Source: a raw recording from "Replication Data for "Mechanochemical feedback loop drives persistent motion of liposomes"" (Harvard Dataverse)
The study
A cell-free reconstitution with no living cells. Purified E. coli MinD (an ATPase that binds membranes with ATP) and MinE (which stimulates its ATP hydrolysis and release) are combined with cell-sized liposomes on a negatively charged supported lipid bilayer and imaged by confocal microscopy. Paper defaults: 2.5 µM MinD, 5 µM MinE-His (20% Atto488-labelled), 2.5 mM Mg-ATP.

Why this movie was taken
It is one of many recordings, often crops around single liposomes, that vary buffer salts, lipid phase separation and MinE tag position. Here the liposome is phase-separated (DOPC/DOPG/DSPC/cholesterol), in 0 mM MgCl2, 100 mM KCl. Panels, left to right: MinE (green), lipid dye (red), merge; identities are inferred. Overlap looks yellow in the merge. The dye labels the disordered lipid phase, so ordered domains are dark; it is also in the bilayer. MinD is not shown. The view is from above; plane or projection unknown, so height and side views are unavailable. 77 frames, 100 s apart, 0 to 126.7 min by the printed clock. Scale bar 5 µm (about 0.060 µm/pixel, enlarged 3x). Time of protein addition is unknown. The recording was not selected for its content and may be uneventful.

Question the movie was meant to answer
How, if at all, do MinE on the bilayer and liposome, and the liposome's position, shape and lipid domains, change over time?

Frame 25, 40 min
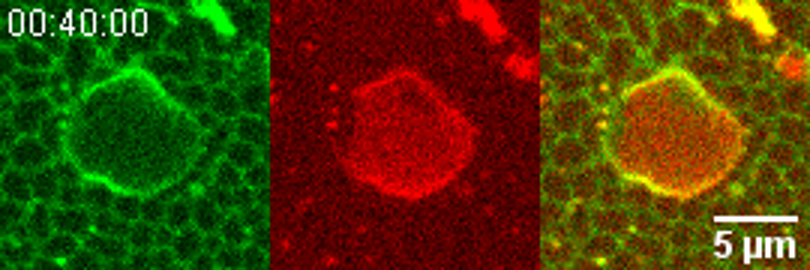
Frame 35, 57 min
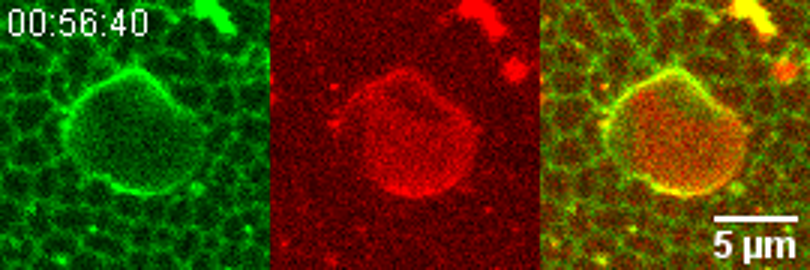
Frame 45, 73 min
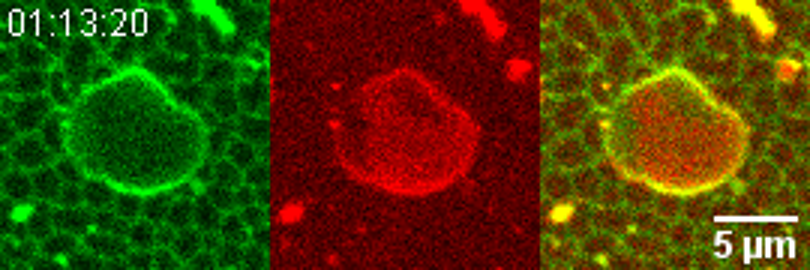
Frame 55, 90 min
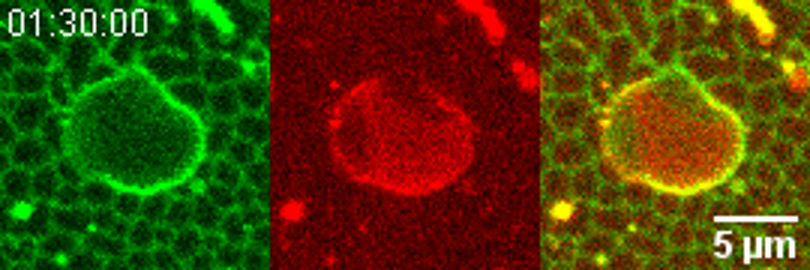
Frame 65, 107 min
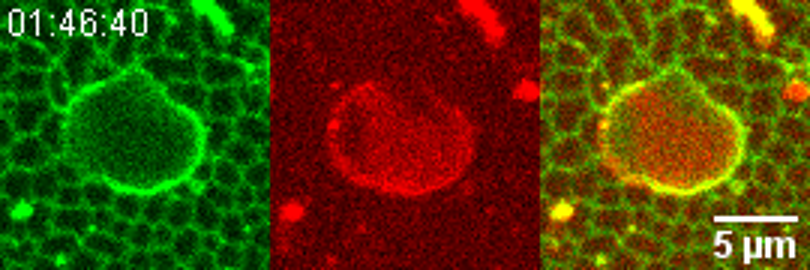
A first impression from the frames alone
Dye-poor gap jumps around a stalled liposome, first in one rotational sense and then back and beyond. Seen: after the outline has nearly stopped changing, disordered lipid at the edge switches position within one or two 100 s intervals after quiet periods. The jumps fall near 35-37, 48-50, 65-67 and 118-120 min, with a slower shift at 78-85 min. The early moves take the gap from the rear to the spotted flank and then the lower flank. Later moves carry it back past the spots, through the rear corner and onto the advancing shoulder. Established: domains in fluid vesicles diffuse, and adhesion or proteins can pin their boundaries. Inference: stick-slip of an ordered domain held by contact sites or Min protein. The reversal argues against steady directed rotation. Min-driven stepping, thermal hopping and tilt are not separated.

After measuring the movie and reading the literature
Dye-poor edge sector hops around a parked vesicle
On one vesicle that had stopped moving and kept an almost fixed outline, the dye-poor (probably ordered) stretch of its edge rested for 10-35 minutes at a time and shifted by about 1-3 micrometres in a few 100-second intervals, first one way round and later back past its starting point, while MinE at the edge changed with it; what holds and releases it is untested.

This is one vesicle, with no Min-free, ATP-free or height data, so the cause is untested. What is seen is clear. Once the phase-separated liposome settles, its outline hardly changes: radius varies by about 0.07 um and area stays 42-44 um2. Yet one sector of its edge, lacking the disordered-phase dye, keeps changing place. It leaves the rear at 37 min, moves further round the spotted flank at 50 min, withdraws at 67 min, slides back through the rear by about 83 min, rests for 35 min, and moves to the other shoulder at 120 min. Its centre moved under 0.5 um in 43 of 55 steps and over 1 um in 7 of 55, three of which belong to the slide. Gaussian walks of the same variance were never so heavy-tailed (0 of 5000).

The first account needs three corrections. The sector is not rigid: its ends move separately. The return is a slide. The first shift coincides with the last change of outline, so three of four isolated shifts occur on an already fixed outline. Step sizes beside the fixed dye spots depend on interpolating over them, and the last frame is poorly located at high thresholds.

Could imaging have made it? Drift, focus and repeated frames are unlikely: the surroundings shift under half a pixel, and MinE changes at the same angles at all four isolated shifts (0.58-0.87, quiet maximum 0.54; the slower frames 48 and 50 do not exceed that). Dark patches inside the footprint persist after the edge gap leaves, against whole-vesicle tilt. The plane or projection is unknown, so a local lift of the wall stays open.

The best reading is an ordered domain of the free membrane whose boundary is intermittently held at the contact rim and then slips. Where it is held is not identified. Only one of three held ends lies near a corner and one of three towards a dye spot, and the gap rested on the sharpest corner, contrary to the published preference of soft disordered lipid for high curvature.

A Min role is possible but unshown. MinE is lower where dye is poor (147 against 176), as expected if proteins follow charged disordered lipid, and neither signal leads at 100 s sampling.

None of five other movies repeats the sequence, and only three were informative: one sudden re-orientation then rotation on a moving vesicle, one rear-held sector, and one mobile vesicle whose dark side changes. The nearest work opened describes static geometric pinning. The record does not mention the effect; the paper could not be read. I regard it as a real single-vesicle event of a known kind.

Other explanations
Min-driven stepping (about 15%): MinE is lower at the dye-poor rim (147) than the dye-rich rim (176) and changes in the same frame; no lead or lag at 100 s. Equally expected if proteins follow the charged disordered lipid. Reversal argues against steady drive. Needs a Min-free control.
Tilt, rolling, or local lift of the wall through the imaging plane (about 20%): global focus shift is opposed by field shift and sharpness; whole-vesicle tilt is opposed by fixed outline and interior patches. Local lift is open because plane and height are unknown.
Unpinned thermal motion (about 13%): explains the shifts but not the rests; a single Gaussian step distribution is rejected in one vesicle. Changing drag or domain size could also give this.
Display, averaging, splice or bleaching artefact (about 2%): opposed by localised sectors of opposite sign, an independent channel, steady background and no repeated frames. Projection is unknown, see tilt.

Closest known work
Nearest opened: PMC7474073 (passages): domains pinned by geometry on colloid-supported vesicles. Same: phase boundaries held in place. Differs: static, rigid scaffold, no Min proteins; its curvature rule does not fit the 35-min rest here. Left as new: a time course of rests, shifts and reversal on one Min-decorated adhered vesicle.
PMC6023006 (passages): review of domain diffusion in giant vesicles, citing Cicuta 2007; free vesicles, no pinning.
PMC12931262 (passages): stick-slip of whole vesicles under a magnetic particle, including Janus vesicles whose boundary is moved by the particle; different drive.
PMC7986748 (passages): MinDE reshape flat vesicles and promote adhesion; no domain shifting in the passages read.
PMC3565373 (abstract only): theory of adhesion and phase behaviour.
PMC5429089 (abstract only): actomyosin cortex reorganises lipid domains.

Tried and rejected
Global drift or focus jump: sub-pixel field shifts, no consistent sharpness change. Duplicate or spliced frames: none. MinE leading or lagging: change correlation peaks at lag 0 (0.13) and is weak elsewhere; aligned emptying and refilling averages change together. Interior rearrangement: dark patches stayed while the gap left. Corner pinning: 1 of 3 held ends near a corner, and the gap rests on the sharpest corner. Gaussian walk: rejected, 0 of 5000 simulations. Automatic outlines before about frame 23 followed bilayer MinE and were not used. Rim near 168-176 deg is interrupted by fixed spots and interpolated; gap ends there (for example frame 36) are uncertain. ED6 step outliers at frames 57-70 look like segmentation errors and Fig-5's largest steps follow a bright particle; both ignored.

